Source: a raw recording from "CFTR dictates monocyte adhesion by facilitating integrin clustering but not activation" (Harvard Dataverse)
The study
The authors examine whether and how CFTR, the channel mutated in cystic fibrosis, affects monocyte adhesion and the integrins involved. Flow-chamber movies were made on three days, with or without the chemokine CCL2 and with 0, 10 or 50 µM CFTR inhibitor.

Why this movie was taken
It is one of many fields collected to compare monocyte behaviour under flow between these conditions. Here the cells had 50 µM CFTR inhibitor (compound and timing not recorded) and no CCL2 (inferred from the folder label). The paper describes a chamber coated with P-selectin and ICAM-1. Monocyte source for this assay and shear stress are not recorded. The image is transmitted light with DIC-like relief; nothing is fluorescently labelled, so integrins cannot be seen. Dark bands at top and bottom appear to be channel walls. Flow runs right to left (inferred). Single panel, 512 x 512 pixels, about 0.97 µm per pixel (inferred); 30 raw frames 0.1 s apart, 0 to 2.9 s (rate inferred), with no registration or shading correction. Time since perfusion began is unknown and cell density varies between fields. 'Adherence' names the assay, not each cell's behaviour.

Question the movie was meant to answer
How do monocytes given CFTR inhibitor without CCL2 behave on this coated surface under flow?

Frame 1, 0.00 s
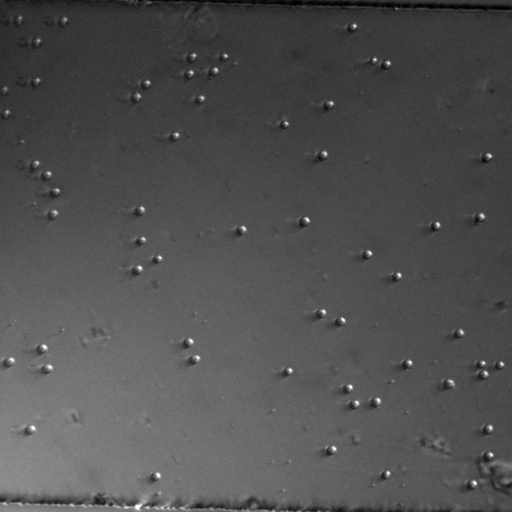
Monocytes are being perfused over a surface that mimics inflamed endothelium, reduced to two ligands. Normally, PSGL-1 on the monocyte forms fast, short-lived bonds with P-selectin that slow the cell into rolling. ICAM-1 is bound by β2 integrins such as LFA-1 and Mac-1, which hold poorly while bent and inactive. A chemokine such as CCL2, acting through CCR2, can switch integrins to extended, high-affinity forms within a second or so, converting rolling to arrest. Here CCL2 is absent and CFTR is inhibited, so the test is whether cells stay on selectin tethers, stop firmly, or fail to hold at all. Any arrest would be ambiguous: in neutrophils, selectin binding itself can extend β2 integrins, and dense P-selectin alone can hold cells firmly (PMC9692129). The integrins themselves cannot be seen.

About 60 monocytes lie scattered between the walls, most of them single, with a few small groups. They are nearly all round, roughly 10 µm across and in similar focus, which suggests they sit close to the coated surface. None has clearly flattened or put out a lamellipodium, so spreading and crawling have not obviously begun. A single frame cannot distinguish arrested, rolling and slowly drifting cells; their displacement along the flow will.

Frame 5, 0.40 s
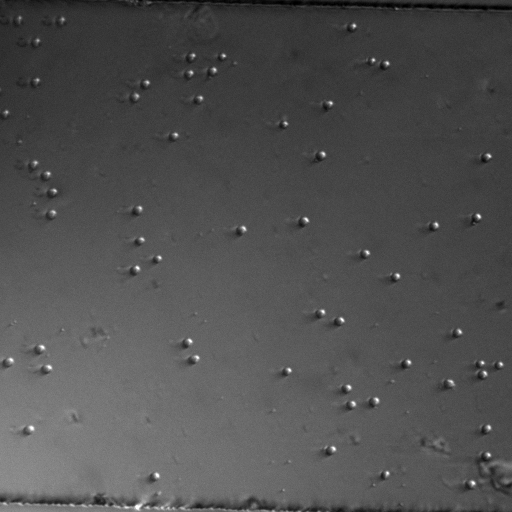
Nearly all the monocytes are rolling slowly rather than arrested. Most move downstream by about 0.5 to 2 µm in 0.4 s, with a median near 1 µm or about 3 µm/s, while debris stuck to the surface stays put, so this is not stage drift. Unbound bodies show what the flow does to things that are not held: one sweeps past near the lower wall at about 1.6 mm/s, drawn out into a faint streak in each exposure. It may be a cell or a smaller particle, and it may travel higher in the channel, but a gap of several hundredfold means the slow cells are held, probably by P-selectin bonds that form in front as those at the rear break.

Neighbours differ: in a trio in the lower half of the channel, one cell advances about 3 µm and the others about 1.5 µm, so the flow alone does not set the pace. Only two cells do not move measurably, one in mid-channel and one irregular cell near the inlet side. They could be integrin-held, on strong tethers or stuck nonspecifically; 0.4 s is too short to tell. One cell at the downstream edge leaves the field. Nobody visibly spreads, so CFTR inhibition without CCL2 has not produced widespread arrest here, though an untreated comparison is needed to credit the inhibitor.

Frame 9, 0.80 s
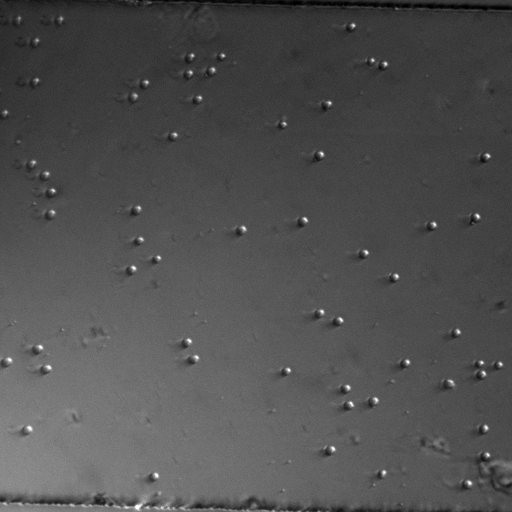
The monocytes keep rolling, at speeds set cell by cell rather than by a shared change in flow. Most advance about 1 µm in 0.4 s (2 to 3 µm/s), while a few cover about 3 µm or more, including two near the lower wall. In the trio in the lower half, the fast cell still gains about 2 µm against 1 µm or less for its partners, but it brakes as it goes, from about 11 to 3 µm/s. Its lead therefore looks like a passing state of few or weak bonds rather than a fixed property of the cell.

One cell on the downstream side of mid-channel advances nearly 4 µm, about 3 µm of it in the last 0.2 s. This fits a loaded tether letting go and the cell slipping, though the bonds themselves are unseen.

The mid-channel cell and the irregular cell still show no measurable movement after 0.8 s, which strengthens the case for firm attachment. Known arrest criteria require longer, however, and β2 integrin–ICAM-1 binding is only one explanation. No rolling cell visibly converts to a stop or detaches.

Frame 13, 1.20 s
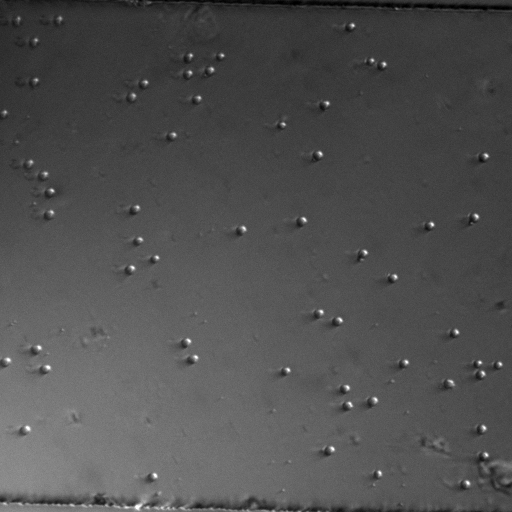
One roller near the lower wall slips and is caught again, while the rest keep rolling and none clearly becomes firmly arrested. This cell, already running at about 8 to 10 µm/s, jumps about 2.5 µm between 0.8 and 0.9 s, gains another 1 µm by 1.0 s, then brakes to about 2 µm/s. Most other monocytes advance about 1 µm in 0.4 s, so a surge in flow is unlikely. In neutrophils rolling on P-selectin, breakage of one load-bearing tether produces such a forward microjump (PMC4928115), and that is the probable cause here. In the lower-half trio, all three cells now advance a similar 0.7 to 1.2 µm: the earlier fast cell has settled down, which favours changing bond number over a lasting difference between cells.

One cell upstream of centre shows a small lump on its side at 1.0 s and keeps it while moving about 1 µm. It appears within about 0.1 s, too abruptly for slow rolling to have turned an existing bump into view. Something may have swung out from beneath the cell, such as a fragment or a membrane extension; it is not evidence of spreading.

The mid-channel and irregular cells have now held for about 1.2 s without measurable movement. That fits firm adhesion, perhaps through β2 integrins, but strong selectin tethering or nonspecific sticking remain possible.

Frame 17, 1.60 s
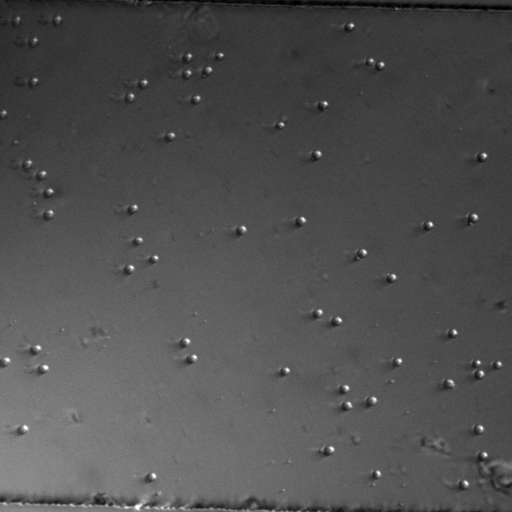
The monocytes continue to roll, and another shows the stepwise motion expected of selectin tethering. This cell, on the inlet side in the lower half of the channel, barely moves until 1.2 to 1.3 s, then jumps about 5 µm by 1.5 s and slows again by 1.6 s. It shifts about 1 µm sideways as it jumps, while nearby monocytes advance only 1 to 2 µm throughout, so a surge in flow is unlikely. Probably a load-bearing P-selectin tether released and the cell slipped until new bonds caught it. The later slowing is too brief to call arrest.

The lump on the monocyte upstream of centre, straight out to the side at first, swings about 30 degrees toward the cell's downstream face as the body advances about 1 µm. Rolling without slip over that distance would turn a 10 µm cell by only about 10 degrees, so the lump is probably moving independently or the cell is twisting.

The mid-channel and irregular cells remain in place after about 1.6 s, still without visible spreading. Firm attachment is therefore more convincing, but its molecular cause is unresolved; most cells remain rollers.

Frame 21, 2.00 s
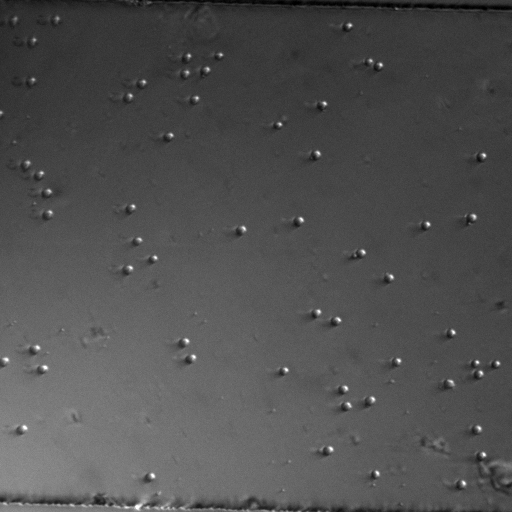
The monocytes stay in slow rolling, but one nearly stalls. The cell in the lower-half trio that was fastest at the start now moves only about 0.3 µm in 0.4 s, while its two partners each gain about 1 µm: the order has reversed. Most monocytes advance about 1 to 2 µm (3 to 5 µm/s), and even the fastest cover only about 3 µm. A roller's speed therefore seems to follow the bonds it holds at the moment, more than a fixed trait of the cell. The stall could be a stronger tether or a brief integrin hold, and it is too short to call arrest. Unbound bodies still streak past at millimetres per second, and none is visibly caught.

The lump on the monocyte upstream of centre swings a further 25 degrees or so toward the cell's downstream side, while the cell moves only about 1 µm. Simple forward rolling would not carry it across the flow axis like this. The cell may be twisting on off-centre tethers, or the lump, perhaps a bleb or attached fragment, may be pivoting in the flow.

The mid-channel and irregular cells have now held for about 2 s without visible spreading. Firm adhesion thus remains a minority behaviour here, with its molecular cause and any effect of the inhibitor unresolved.

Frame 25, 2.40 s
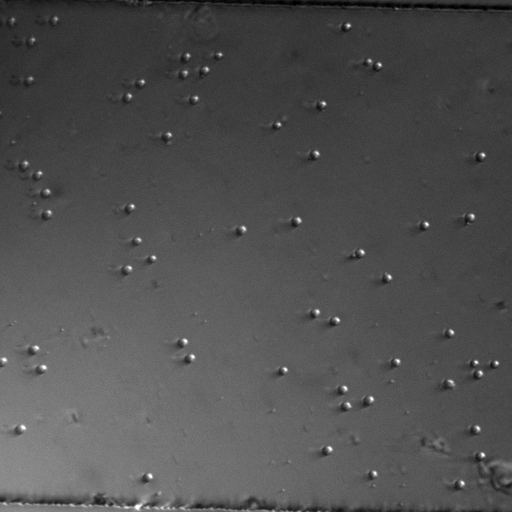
The monocytes remain in slow rolling, most advancing about 1 to 2 µm in 0.4 s and the quickest about 2.5 µm, with no large jump. One of the quickest, near mid-channel just upstream of centre, speeds up gradually from about 4 to 9 µm/s. This fits a cell holding progressively fewer P-selectin bonds, with no single release producing a visible slip.

A roller downstream of centre shows a side lump that appears within about 0.1 s at 2.4 s, too abruptly for slow rolling to have turned it into view; a fragment or membrane extension may have swung out from beneath. On another roller upstream of centre, a small lump that lay nearer the downstream face is now out at the side as the cell advances about 2 µm, enough for a 10 µm cell rolling without slip to turn by about 20 degrees. The lump that had swung downstream on the other cell now stays there as they move together; perhaps it has aligned with the flow.

The mid-channel and irregular cells have held for about 2.4 s. The stalled cell of the lower-half trio again moves only about 0.3 µm, making roughly 0.6 µm in 0.8 s. It is the closest any roller comes to stopping, but this may be a long tether pause.

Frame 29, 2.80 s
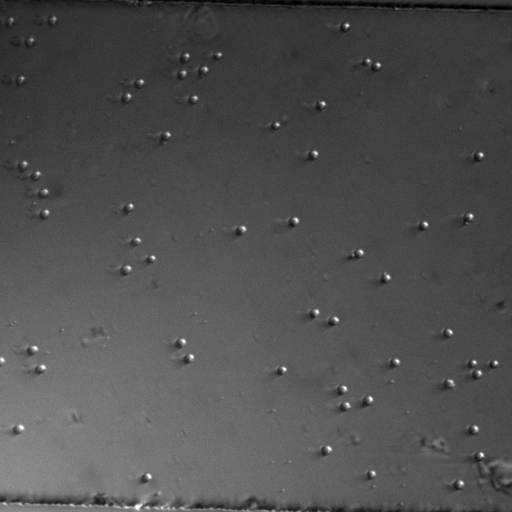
One monocyte probably breaks a load-bearing P-selectin tether and is caught again. This cell, on the downstream side near the upper wall, had crept at about 1 µm/s at first and then quickened. It now travels about 8 µm, about 7 µm of it in the first 0.2 s, and blurs along the flow at 2.5 s because it moves during the exposure. It then falls back to about 5 µm/s and stays close to the surface. Monocytes around it advance only 1 to 2 µm, so the slip is local, and the prompt slowing fits new tethers taking the load without chemokine. Slowing is not arrest.

The lump on the roller downstream of centre turns only modestly, from just behind the cell's side to about square with the flow, while the body advances about 1 µm. That could be slight twisting or a pivoting fragment; simple rolling is not clearly excluded.

The stalled cell of the lower-half trio begins to move again, reaching about 3 µm/s by 2.8 s, so its halt was a pause rather than arrest. The mid-channel and irregular cells have held for about 2.8 s without spreading: stable attachment remains rare, and this field alone cannot show what CFTR inhibition changed.

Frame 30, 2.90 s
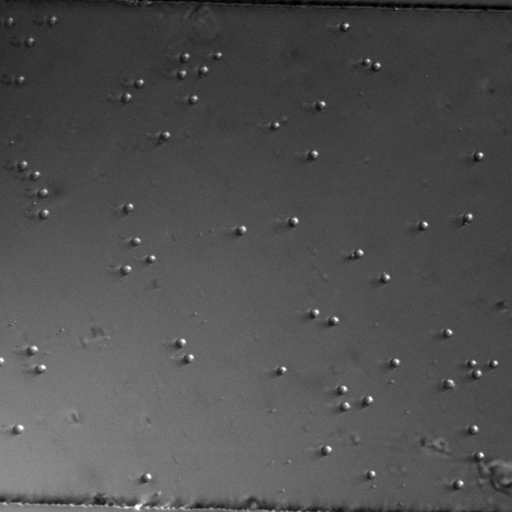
The monocytes keep rolling slowly on what are probably P-selectin tethers, and nothing new happens in this last 0.1 s. Most advance about 0.5 µm or less, too little to rank their speeds, while a few downstream rollers gain a little under 1 µm. No cell visibly slips, detaches or starts to spread, and the side projections stay close to their positions.

The mid-channel and irregular cells have now held for the whole 2.9 s, making them the best candidates for firm adhesion, though integrin binding and nonspecific sticking look alike here. Overall, with CFTR inhibited and no CCL2, this field shows mostly selectin-like rolling with rare stable attachment. That fits β2 integrins not fully activated without chemokine, but it does not show them idle: in neutrophils, P-selectin engagement partly activates β2 integrins, which then slow rolling on ICAM-1 (PMC9692129). Any contribution from the inhibitor can only be judged against untreated and CCL2-treated fields.

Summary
Monocytes under flow roll when P-selectin bonds form ahead of the cell as older ones break behind it. Firm arrest normally requires β2 integrins to be activated and to bind ICAM-1. Here nearly all of about 60 monocytes crept downstream throughout the movie. Most travelled about 5 to 15 µm by 2.9 s (median near 9 µm), or roughly 2 to 5 µm/s at the inferred frame rate, while most surface debris stayed still. Unbound bodies crossed the field as faint streaks at about 1.6 mm/s or more, several hundred times faster, and none was visibly captured. Such slow travel fits P-selectin-supported rolling, perhaps slowed further by partly active β2 integrins on ICAM-1, although the bonds are unseen.

Three monocytes moved in clear abrupt slips, at 0.8 to 1.0 s, 1.3 to 1.5 s and 2.4 to 2.6 s, then slowed while their neighbours kept their pace. Probably a loaded tether broke and others took over. Another roller nearly stalled from 1.6 to 2.4 s and then moved on. A few rollers carried side projections from the start, and two more appeared abruptly at 1.0 and 2.4 s.

Only a mid-channel cell and an irregular cell on the inlet side held position throughout. No roller clearly converted to lasting arrest, and none visibly spread or left the surface. Cells were lost only by moving out at the downstream edge.

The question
The movie answers the question partly. With 50 µM CFTR inhibitor and no CCL2, the monocytes in this field mostly interact with the surface by slow rolling, and stable attachment is rare. Comparing 0.00 s with 2.90 s shows this best: nearly every cell is displaced, but two are not. The frames from 0.8 to 1.0 s, 1.3 to 1.6 s and 2.4 to 2.8 s show slips followed by slowing.

This movie alone cannot show whether the inhibitor changed anything. In two fields of the same day without inhibitor or CCL2, monocytes also rolled, with only about 2 to 5% of tracked objects still, so no large effect on rolling is evident. Chemokine separates the conditions: about 90% were still in one CCL2 field, but only about 20% in one field with CCL2 plus 50 µM inhibitor. These are single fields, some still objects may be debris, and density varies, so the pattern is suggestive only. The movie does not reveal integrin state, and 2.9 s is too short to confirm durable arrest. Replicate fields, including 10 µM inhibitor, each with and without CCL2, are needed.

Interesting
1. A roller's speed did not last. Speeds in successive 0.4 s intervals were correlated, but the correlation had nearly vanished after 1.2 s, and in one trio the fastest cell became the slowest. This points to the bonds held at the moment rather than to fixed differences in PSGL-1 or cell size; patchy ligand could also contribute. The fading is clear but its cause is not. Tracking successive cells over the same spots, with PSGL-1 labelled and the coating mapped, would separate these causes.

2. Side projections on some rollers changed position. One, upstream of centre, swung from the side toward the downstream face from 1.2 to 2.0 s, more than rolling would turn it; another moved the opposite way, from nearer the downstream face to the side. They could be blebs, attached fragments or membrane pulled by flow, including a released tether carried forward as a sling, as neutrophils can do at high shear (PMC4928115). I am fairly sure of the movements but unsure of their identity. Faster, higher-magnification imaging with membrane dye and a viability marker would help.

3. The two stationary monocytes did not spread. They may be integrin-held without full outside-in signalling, recently attached, or stuck nonspecifically; the irregular one could be a damaged cell. I am confident they held position, but not why. β2-blocking antibody, EDTA, surfaces lacking ICAM-1 and longer recordings would test this.

